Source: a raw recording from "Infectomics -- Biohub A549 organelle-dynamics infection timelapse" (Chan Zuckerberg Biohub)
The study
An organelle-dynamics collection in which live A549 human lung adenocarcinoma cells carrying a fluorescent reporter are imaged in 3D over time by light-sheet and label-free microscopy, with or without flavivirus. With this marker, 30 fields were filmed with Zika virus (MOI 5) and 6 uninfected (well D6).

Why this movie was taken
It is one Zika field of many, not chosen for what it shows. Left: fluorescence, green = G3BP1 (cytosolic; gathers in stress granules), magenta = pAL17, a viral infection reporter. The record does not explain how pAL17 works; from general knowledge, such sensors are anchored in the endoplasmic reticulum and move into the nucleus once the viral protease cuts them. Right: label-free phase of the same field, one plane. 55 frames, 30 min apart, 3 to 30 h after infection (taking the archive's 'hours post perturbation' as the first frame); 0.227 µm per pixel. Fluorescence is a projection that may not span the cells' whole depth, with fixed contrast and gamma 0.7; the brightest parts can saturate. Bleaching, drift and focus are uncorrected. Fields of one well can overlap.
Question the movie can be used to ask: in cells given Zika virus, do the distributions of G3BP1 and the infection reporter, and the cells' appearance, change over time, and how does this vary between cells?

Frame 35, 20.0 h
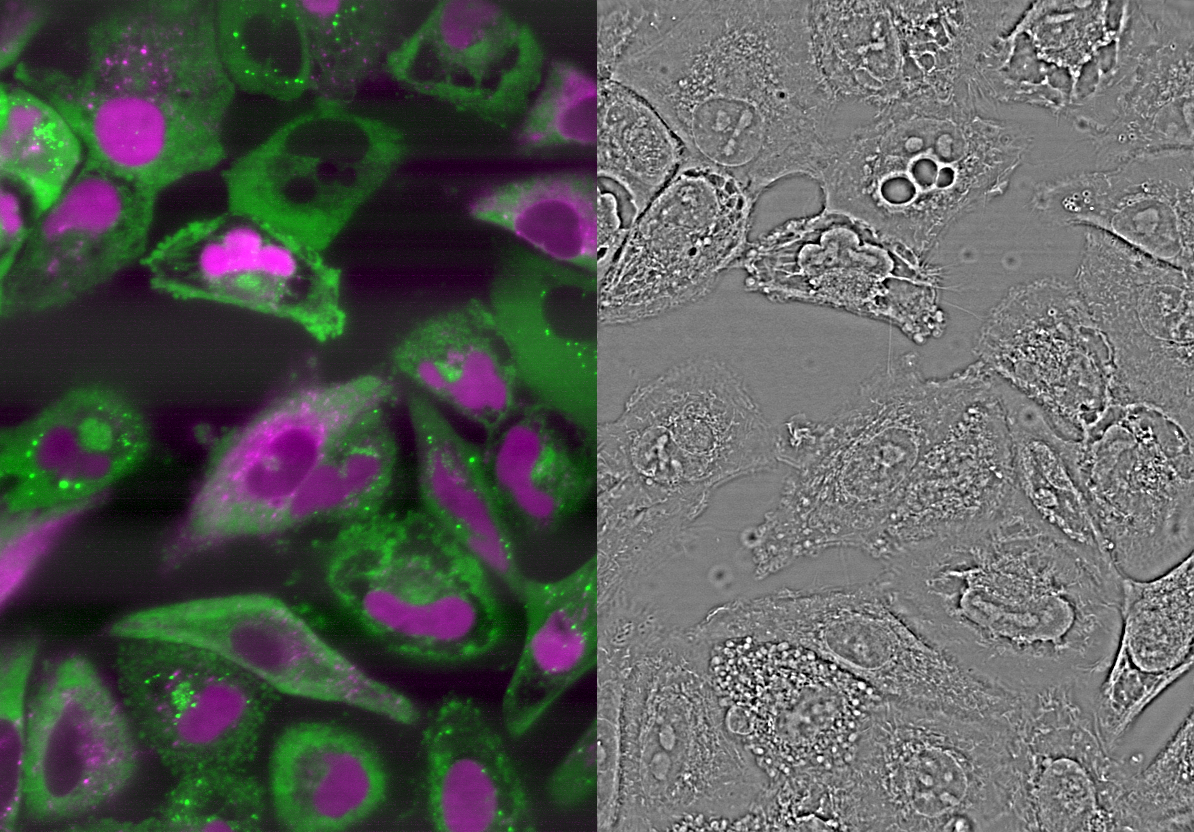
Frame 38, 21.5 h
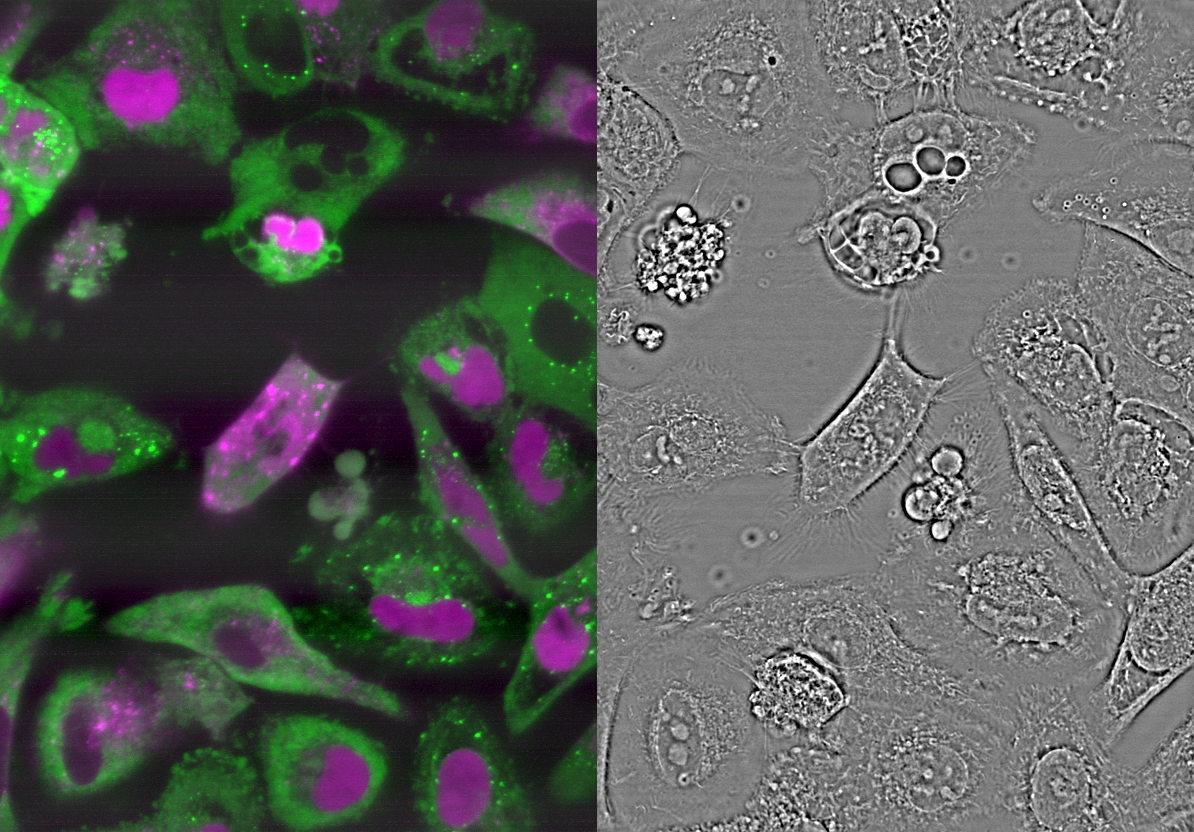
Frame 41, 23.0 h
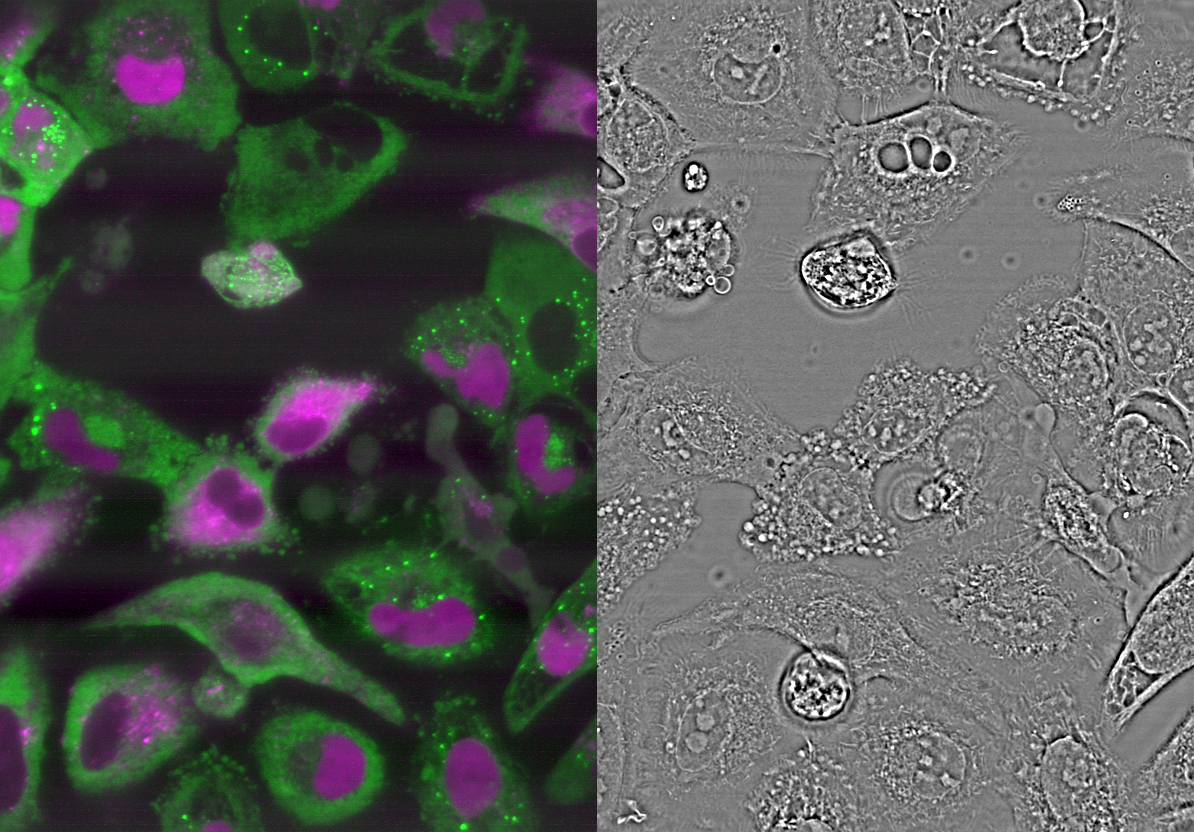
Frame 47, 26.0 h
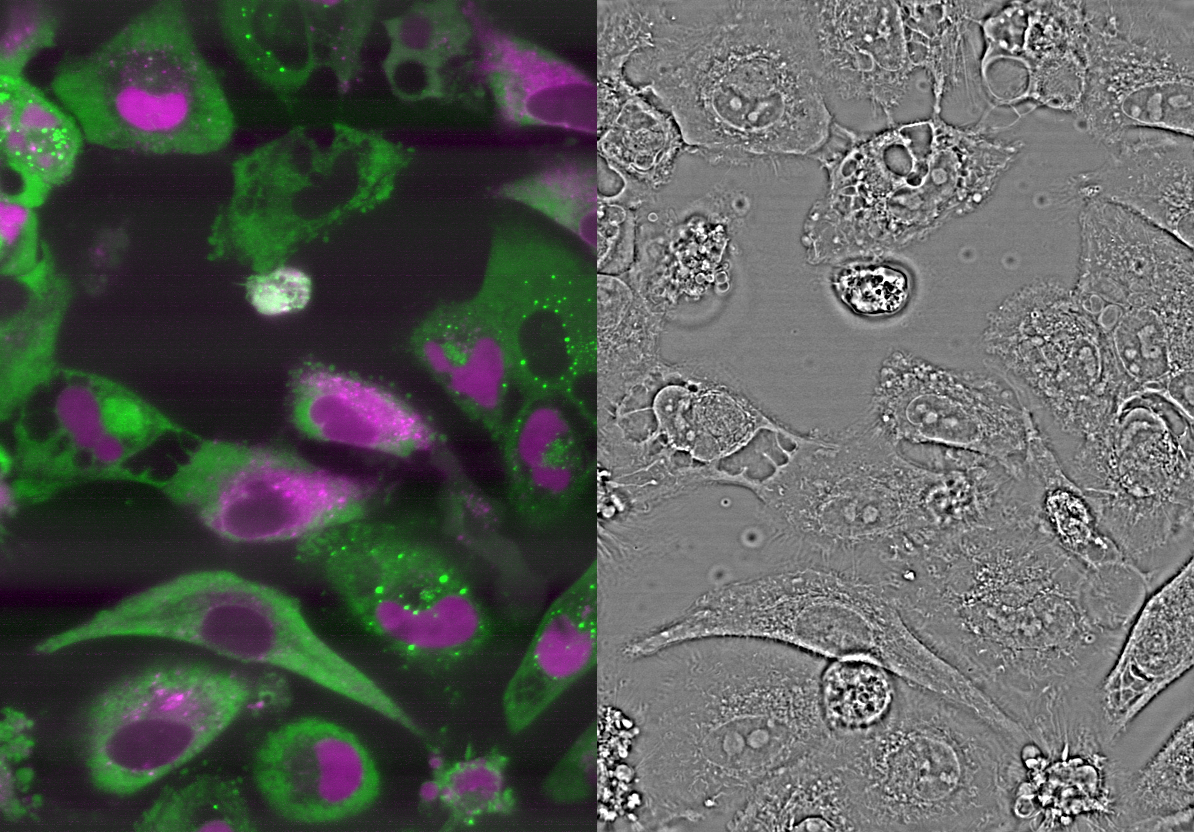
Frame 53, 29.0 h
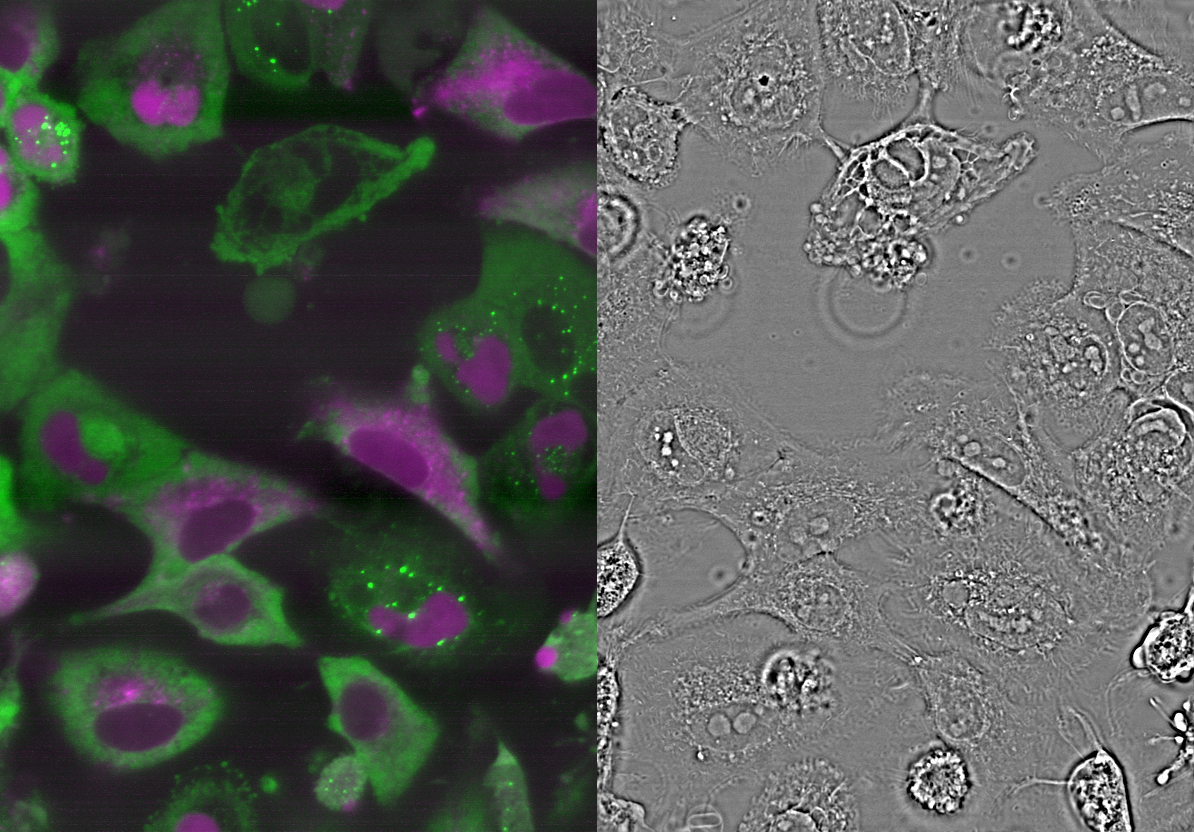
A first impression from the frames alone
Large vacuoles and stress granules tend to exclude each other, and vacuolation can reverse. The left-edge cell loses its granules as peripheral G3BP1-free spaces appear (about 23.5-24 h), stays largely granule-free while they last, clears them by about 28.5 h and shows foci again at 30 h. The crescent-nucleus cell vacuolates around 19.5-20.5 h, then recovers and carries discrete foci to the end. The intensely pAL17-positive and top-right cells vacuolate without prominent granules. In the pAL17-poor pair, one partner has granules and the other only vacuoles. Established: paraptosis-like vacuolation generally needs ongoing protein synthesis, whereas stress granules accompany translation block. Inference: a cell that arrests translation may spare its ER from swelling, making these two alternating or competing responses. Counterexample: the coarse lower-left cell carries vesicles and foci together. Some of the left-edge spaces may be gaps in a retracting margin.

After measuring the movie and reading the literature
Zika vacuoles can reverse; granules often coexist
Of 15 vacuole-filled cells examined closely in five Zika-exposed fields, 7 also kept stress-granule-like dots for two hours or more, so the two do not generally exclude each other; in 4 cells the vacuoles clearly vanished again, and in 2 of those the dots were lost and came back about two hours later.

The proposed cause, translation arrest sparing the ER, could not be tested: translation, eIF2a and ER lumen were not imaged. The part that could be tested, whether vacuoles and G3BP1 foci exclude each other in one cell, came out against the claim.

Late in the movies many Zika-exposed cells gather G3BP1 into dots and many fill with G3BP1-free vacuoles. In zoomed crops of five fields I examined 15 vacuolated cells. Seven carried vacuoles and dots together for two hours or more, at least one in every field, including the main movie's top-right cell, which the reader listed as granule-free. Four lost or reduced their dots around peak vacuolation; four had vacuoles without evident dots. These were conspicuous cells, chosen without blinding, so the fractions are not population estimates.

Reversal is real. In the left-edge cell, spaces bounded in phase and bridged by strands open at 23.5 h, peak at 26-26.5 h and are gone by 28.5 h; they are not margin gaps. Three B6 cells also recover; the crescent cell does so less cleanly.

Two of the four clear reversers show a fuller sequence. In the left-edge cell, foci that were already declining overlap with small vacuoles, fall to 0-1 from 25 h, and return at 30 h. In B6 cell B, 13 foci coexist with vacuoles at 15 h, none remain from 17 h, vacuoles are gone by 18.5 h, and foci return at 20.5 h. Because both cells pass about two hours with neither, one state does not simply replace the other. The other two reversers did not regain foci.

A juxtanuclear G3BP1 body is bright in these two cells when foci are missing and dim when they return, but the left-edge cell earlier has both, the crescent body peaks with 11 foci, and B6 cell B's body dims before foci return. A trade-off between body and foci is therefore only a suggestion.

The projection may not span the cell, so foci could leave it, or foci above a vacuole could be flattened beside it. Phase confirms the vacuoles, losses are gradual, and neighbours keep foci, but the single-frame change at 30 h could include a z-shift. One uninfected field shows neither a vacuole wave nor a rise in foci.

Zika-induced vacuoles (PMC9555206, abstract) and G3BP1 relocalisation (PMC6613768, opened) are known. What remains new is their timing in single live cells. The foci might be RNase L-dependent bodies (PMC7008361, abstract). A blinded census of all fields with ER, dsRNA and translation markers would decide whether the two-cell sequence is coupling or coincidence.

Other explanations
1. Mutual exclusion through translation arrest sparing the ER. For: left-edge cell, crescent cell, B6 cell B at frames 29-30, and 4 of 15 cells with vacuoles but no foci. Against: 7 of 15 coexist for >=2 h; in the top-right cell and C5 top-left cell foci appear after vacuoles open; two reversing cells stay focus-free for 1.5-2 h with no vacuoles. As a rule, about 5%; for a subset it remains open.
2. Osmotic or volume change dissolving foci. For: fast, reversible swelling. Against: left-cell cytoplasmic G3BP1 is 0.21-0.26 at peak and 0.18-0.21 after, no dilution; no volume measured. About 20%.
3. G3BP1 or RNA shared between foci and the juxtanuclear body, vacuoles incidental. For: left-cell body about 2.5x cytoplasm while focus-free, 0.89 at foci return; B6 cell B 2.45 at frame 28, 1.12 at 36. Against: left-cell body 1.8-2.1 with foci at frames 30-36; crescent body highest, 2.74, with 11 foci at frame 39; B6 cell B body already fell to 1.15 before foci returned; C5 shows body with foci. About 20%.
4. z-shift or partial-depth projection creating apparent loss. For: left-cell body vanishes at frame 55. Against: loss over several frames, nucleus sharp, neighbours keep foci, phase confirms the vacuoles. About 15% for the focus loss; it cannot create the coexistence-and-phase-bounded vacuoles easily, though foci above a vacuole could be projected onto one cell image.
5. Foci are RNase L-dependent bodies. Not testable with G3BP1 alone; 30-40%.

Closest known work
Nearest paper opened (passages only): PMC6613768, Zika subverts stress granules. Same: G3BP1 and other granule proteins relocalise in Zika infection, several markers at replication sites. Differs: immunofluorescence; arsenite-induced granules are restricted; my term search turned up nothing on vacuoles or live tracking. Left as new: the within-cell timing of vacuoles and G3BP1 foci, including coexistence and reversal.
Not opened, abstracts only: PMC7508361 (Zika in muscle cells, caspase-independent death; excerpt cut off) and PMC9555206 (heparin inhibits Zika-induced vacuoles, a signature of paraptosis): vacuolation known. PMC10830107 (G3BP1 condensation of Zika RNA correlates with replication-organelle disruption). PMC7008361 (RNase L-dependent bodies). PMC6385239 (vacuolation blocked by cycloheximide) against PMC5520731 (cycloheximide promotes paraptosis). PMC8857493 (flavivirus stress granule disassembly).
From memory, not retrieved: Monel et al. 2017 on Zika vacuolization and paraptosis-like death; oscillating stress granules in hepatitis C infection.

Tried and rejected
First spot count took vacuole rims and texture for spots; replaced by a round-foci test. First tracking script returned nothing; rerun. The dark fraction includes exterior and is only supportive; it did not cleanly register the crescent recovery (0.29 at frame 36, 0.17 at 37, 0.25 at 38). The round-foci test found only 2 foci in B6 cell A, where the eye sees several at frames 24-26. Its body ratio there falls to 1.38 at frame 37 although the image still shows a bright body, so that cell's numbers are unreliable. B6 cell B is invalid after frame 40. Some foci also fade in a still-vacuolated D5 cell (frames 40-42), and C5 top-left was vacuolated without evident foci at 28-31 before coexistence. The coarse lower-left cell named by the reader was not examined up close. No association statistic: the 15 cells are a convenience sample. One of four listed uninfected fields opened.

